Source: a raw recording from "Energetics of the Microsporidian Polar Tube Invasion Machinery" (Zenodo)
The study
The authors film live spores of the microsporidian Anncaliia algerae in a polar tube firing (germination) assay. The polar tube is the organelle these parasites use for invasion. Methylcellulose, a thickener, raises the viscosity of the medium; the conditions are 0% (control), 0.5, 1, 2, 3 and 4%.

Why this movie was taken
It is one of many single-spore recordings collected across these conditions to examine firing in media of different viscosity; this one is at 3%. It is a single panel with one greyscale transmitted-light channel (exact contrast method uncertain). There is no fluorescent label: brightness reflects refraction and focus. 211 frames, 7.59 ms apart (about 132 per second), cover 0 to 1.59 s. Field 29.4 by 58.1 µm, 0.1524 µm per pixel. Time 0 is only the clip start; the germination trigger, its timing and the temperature are unknown. The authors cropped the clip in space and time around one spore, but other spores and their tubes may be in view. All frames are kept, with light smoothing and a fixed nonlinear contrast curve that boosts faint detail. Objects out of focus may blur or be lost.

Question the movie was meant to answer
What does a spore do during the germination assay in this thickened medium, and how do any changes unfold in time and space?

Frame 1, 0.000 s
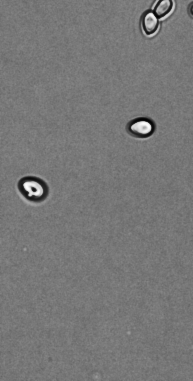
Each ovoid body is a dormant-type spore of *Anncaliia algerae*, roughly 4 to 5 µm long, built to deliver its infectious sporoplasm into a host cell. From other work, a chitin and protein wall encloses the sporoplasm and nuclei, a polar tube anchored at the apex and coiled inside, the membranous polaroplast and a posterior vacuole. On germination, internal pressure, thought to be osmotic, probably ruptures the thin apical wall. The tube then shoots out, most likely by turning inside out, and the cargo is squeezed through it, all typically within a second or two. Methylcellulose raises the drag on the emerging tube, so this assay asks how firing copes with a costlier load.

At the start no spore has a visible tube outside its wall, so none has detectably fired. The two isolated spores keep strongly refractile interiors inside smooth, closed outlines, consistent with packed, unreleased contents. The left-hand spore's interior is uneven, with a dark central spot and a small side lobe; this could be the posterior vacuole, rearrangement before firing, or simply its tilt and focal height. The touching pair looks greyer inside, through focus or lower content density. Which spore will fire, if any, cannot yet be told.

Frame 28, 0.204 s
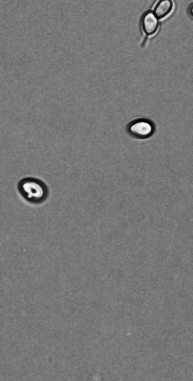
The lower spore of the touching pair has germinated and is everting its polar tube. Its pole is closed until about 0.08 s. At 0.09–0.11 s a small nub breaks the pole facing away from its neighbour, marking that end as the apex, and it becomes a short, nearly straight tube of about 1.4 µm by 0.167 s and 2 µm by 0.204 s. Internal pressure has probably ruptured the apical wall and is pushing tube through the opening. The visible tip creeps forward at only about 10–20 µm/s, unevenly but without a lasting trend. Methylcellulose drag could contribute to this slow start, but so could a partly blocked opening or friction on the stored coil, and a tube tilting out of focus would also look slower.

The spore keeps its shape and much of its internal contrast, so most of its contents probably remain inside. Its greyer interior therefore did not mean it was spent. The isolated spores stay closed, and the left-hand one's unchanged lobe weakens the idea of rearrangement before firing.

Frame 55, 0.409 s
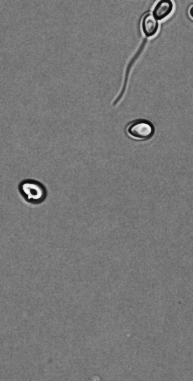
The lower spore of the touching pair is now entering the fast phase of firing. Its polar tube grows from about 2 µm to nearly 12 µm, and the tip accelerates from about 12 µm/s to roughly 30 µm/s by 0.30 s, then to 45–80 µm/s. The slow start was therefore not drag bringing the tube to a stall. Perhaps the apical opening cleared or the coil freed itself, but focus also shifts around 0.32–0.38 s.

The tube bends about midway at 0.341–0.379 s, and that bend stays nearly in place while new tube extends beyond it. This favours eversion, with material added at the tip and the older wall stationary, which would limit drag in methylcellulose.

The firing spore keeps its outline, while its interior turns greyer and a curved inner body becomes visible. Its unfired neighbour greys by the same amount at the same moment, so the greying itself reports the focus shift, not lost contents. The inner body may reflect coils leaving and rearrangement, or simply a different optical section. No cargo is visible at the tip.

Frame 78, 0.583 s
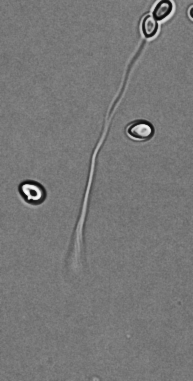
The firing spore is now in its fastest phase yet, everting its polar tube from about 12 µm to at least 37 µm, roughly eight spore lengths. The tip advances at about 70 µm/s at first, passes 160 µm/s by 0.500 s and peaks near 210–220 µm/s around 0.522 s. The spore is therefore still delivering strong drive in 3% methylcellulose, with no sign that drag has stalled it. Perhaps uncoiling becomes easier as the tube empties from the spore.

The apparent slowing afterwards, to roughly 180 and then 150 µm/s, is uncertain because the distal tube leaves focus. Its flared end is probably this defocus, not swelling or emerging sporoplasm.

Each new bend stays nearly fixed while tube extends beyond it, strengthening the case for eversion at the tip. The spore body keeps its outline and inner body, but this cannot by itself show how much cargo has entered the tube. Its touching neighbour and both isolated spores remain unfired.

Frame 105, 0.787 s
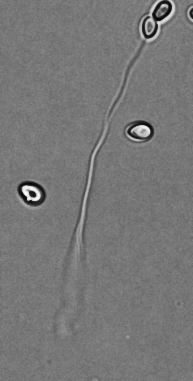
The polar tube is ending its fast eversion: its visible length rises from about 37 to 48 µm, roughly ten spore lengths, with nearly all the gain before 0.69 s. The tip still advances at about 120 µm/s until 0.651 s, slows to roughly 45 µm/s by 0.681 s, then barely moves. The stored tube has probably almost run out, or the driving pressure has fallen. Drag alone would more likely slow it gradually, but the far end lies well out of focus, so tube tilting away from the focal plane could hide further growth.

The established bends hold their places, as expected if the older wall stays put while the tip everts.

By 0.757–0.787 s the tip looks slightly rounder and brighter. This may be cargo arriving or a curled end, but blur cannot be excluded. The spore keeps its outline and inner body, so sporoplasm passage is not yet demonstrated. The other spores remain unfired.

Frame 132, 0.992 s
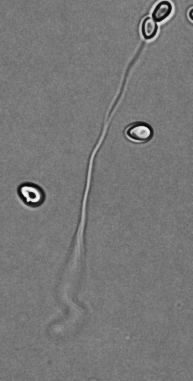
The polar tube has stopped advancing, and its far end is now buckling. The tip gains almost no forward distance after about 0.85 s, then moves about 1.5 µm sideways and 1.5 µm back. Just behind it, a bend is visible by about 0.83 s and deepens into an S-shape by 0.992 s. The last part of the tube probably still receives a little new length, or is pushed from within by moving contents, while viscous resistance at the tip makes it fold. Elastic relaxation of the tube, or tilt through the focal plane, could also produce the S. The thickener is not required for such folding, because in recordings without methylcellulose tubes also bend or curl at the far end after stopping, and in other work extruded *A. algerae* tubes carry a J-shaped terminal hook (PMC10468886).

The proximal tube keeps its established bends, so the change is confined to the distal end. From about 0.90 s the tip shows a more distinct rounded spot, which could be emerging sporoplasm but is at least as likely a tube end turned along the viewing axis; a tube in unthickened medium shows a similar spot that later uncurls. The fired spore's outline and inner body look unchanged, so cargo transfer remains unproven. The other spores stay unfired.

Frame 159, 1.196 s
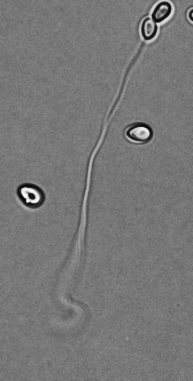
The everted polar tube has essentially come to rest, with only its far end still folding slowly. The S-bend tightens into a hook, while the terminal part draws back by roughly 1 µm, mostly before about 1.09 s, and no forward advance resumes. A flexible end relaxing against viscous medium could do this, as could slight residual pushing from within; tilt through the focal plane could also mimic the shortening.

The rounded spot at the tip loses definition by about 1.03–1.06 s and becomes a diffuse curl. This weakens the earlier suggestion of emerging sporoplasm, since a growing droplet of cargo should persist or enlarge, though one moving farther out of focus could still be missed.

The proximal tube holds its bends, and the fired spore keeps its outline and inner body. Eversion is therefore probably complete or arrested, while cargo delivery remains undemonstrated. The other spores remain unfired.

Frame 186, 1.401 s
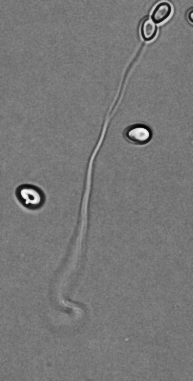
The fired polar tube is now almost static: it does not advance, and its folded end, already a few micrometres short of its furthest reach, shifts by only about 0.5 µm. From other work on *A. algerae*, the tube enters a static phase after full extension, before sporoplasm emerges at its far end (PMC10381864). This plateau would fit such a pause, but also an arrested firing or cargo leaving out of focus.

The proximal and middle bends stay put, so any remaining pressure in the spore is no longer moving the tube visibly. The terminal hook remains, with its faint outer curl a little more compact by 1.363–1.401 s. This could be slow elastic relaxation against the viscous medium, but a slow focal drift that also alters the unfired spores is at least as likely.

The unfired spores grow brighter inside with that drift, whereas the fired spore does not. Its interior therefore probably holds less refractile material than theirs, as expected if much of the sporoplasm has already entered the tube. No rounded body appears or grows at the tip, so delivery remains undemonstrated. The other spores have not fired.

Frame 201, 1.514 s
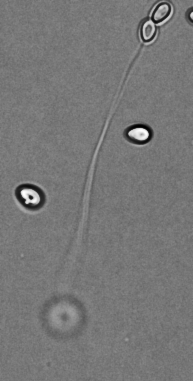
The fired spore is now probably delivering its sporoplasm: a rounded body appears at the far end of the polar tube, the first good evidence of cargo release. The terminal hook is still plain at 1.454 s. A faint disc gathers beside it by 1.476 s, and by 1.514 s a clear round body replaces the hook. This is about 0.7 s after the tube stopped advancing, fitting the static phase known from other work. Its apparent width of 5–7 µm is inflated by defocus, so its true volume is unknown. A curled tip moving along the focal axis could also give rings, but the unfired spores show only a slow, continuing focal drift, not an abrupt change.

The tube loses about a third of its contrast along most of its length and looks thinner, and its fixed bends soften into a smoother curve by 1.514 s, probably because contents are leaving and internal pressure is falling. In another microsporidian, empty tubes are narrower than cargo-filled ones (PMC10931468).

The spore's inner body hardly changes during this release. With focus back near its starting level, its unfired neighbour has nearly regained its starting look, while the fired spore's interior is clearly less refractile than before firing. Much of the cargo had therefore probably left the spore for the tube before emerging at the tip.

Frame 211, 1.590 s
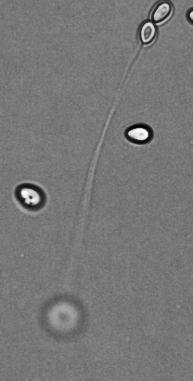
The sporoplasm has probably finished emerging, and the emptied polar tube is relaxing behind it. The round body at the tube's far end keeps its position and apparent size of about 7 µm across its defocused rim. It gains contrast until about 1.56 s and then holds steady, while its central dark spot fades; late-arriving material or a slight focus change could explain this. Its persistence strengthens the cargo reading over a transient curled tip, and suggests that most of the visible release was over within about 0.1 s.

The tube grows fainter and thinner, and its remaining curves flatten, as expected if contents and pressure have left it. The fired spore also shifts about 0.45 µm toward its tube, mostly by 1.55 s, while its touching neighbour does not follow and the nearest isolated spore stays put. The tube is therefore probably shortening slightly and pulling on the spore, since straightening alone would push the ends apart. From other work, *A. algerae* tubes shorten rapidly after cargo release (PMC10468886).

The fired spore's wall and inner body persist, but its interior grows less refractile while the unfired spores brighten, so it is probably depleted. The other spores remain unfired. In 3% methylcellulose, this spore thus probably completed the whole sequence, from tube emergence to cargo release, in about 1.4 s.

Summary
An *A. algerae* spore stores a coiled polar tube and, as known from other work, fires it under internal pressure to carry its sporoplasm into a host cell. Here the lower spore of the touching pair was closed until about 0.08 s and showed a nub at its apex by 0.09–0.11 s. After a slow start at 10–20 µm/s, its tube reached about 12 µm at 0.409 s, peaked near 210–220 µm/s around 0.522 s, and largely stopped at 47–48 µm by 0.69 s. Bends stayed put while new tube appeared beyond them, favouring eversion at the tip. From about 0.83 s the far end folded into an S and then a hook, while the proximal tube held its shape. After a pause of about 0.7 s, a round body, probably sporoplasm, replaced the hook between 1.476 and 1.514 s and persisted to 1.590 s. The tube meanwhile became fainter and straighter, as expected if it emptied. The fired spore's interior ended less refractile than before firing, unlike its neighbour's. The other spores showed no firing.

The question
The movie answers the question partly. It clearly shows that a spore can evert a long tube in 3% methylcellulose, from its first nub at about 0.1 s, through rapid growth (0.409–0.69 s), to a plateau (0.992–1.401 s). It then shows probable cargo release at the far tip (1.476–1.590 s), about 1.4 s after emergence. The release rests on an unlabelled, defocused body, so its identity and volume are unproven. Late tube lengths and speeds are minimum estimates because the distal tube leaves focus. The terminal folding is not peculiar to the thickener, since tubes in recordings without it also bend or curl at the end. Without the germination trigger or a measured set of firings across viscosities, this single firing cannot show whether thickening slowed or altered the process.

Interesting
First, the tube was fastest after it had already passed about 12 µm (0.409–0.522 s). Release of friction among the remaining coils, or delayed pressure build-up, could explain this. I am fairly confident in the acceleration, but not its cause. Three-dimensional tip tracking across viscosities, with modelling of coil friction, would test it.

Second, the round body appeared abruptly after a long pause, yet the spore's interior had already lost refractility, compared at similar focus, by 1.457 s. Cargo may have been waiting in the tube until an opening or a second pressure rise freed it. The pause is clear, the mechanism speculative. Labelled nuclei and membrane, imaged in a volume, would show where cargo waited.

Third, during release the tube straightened and the fired spore moved roughly 0.6 µm toward it, away from its neighbour, while the nearest isolated spore stayed put (1.401–1.590 s). This may reflect tube shortening or tension as it empties. I am confident of the movement, less of its cause. Marking points along the tube would separate true shortening from tilt.

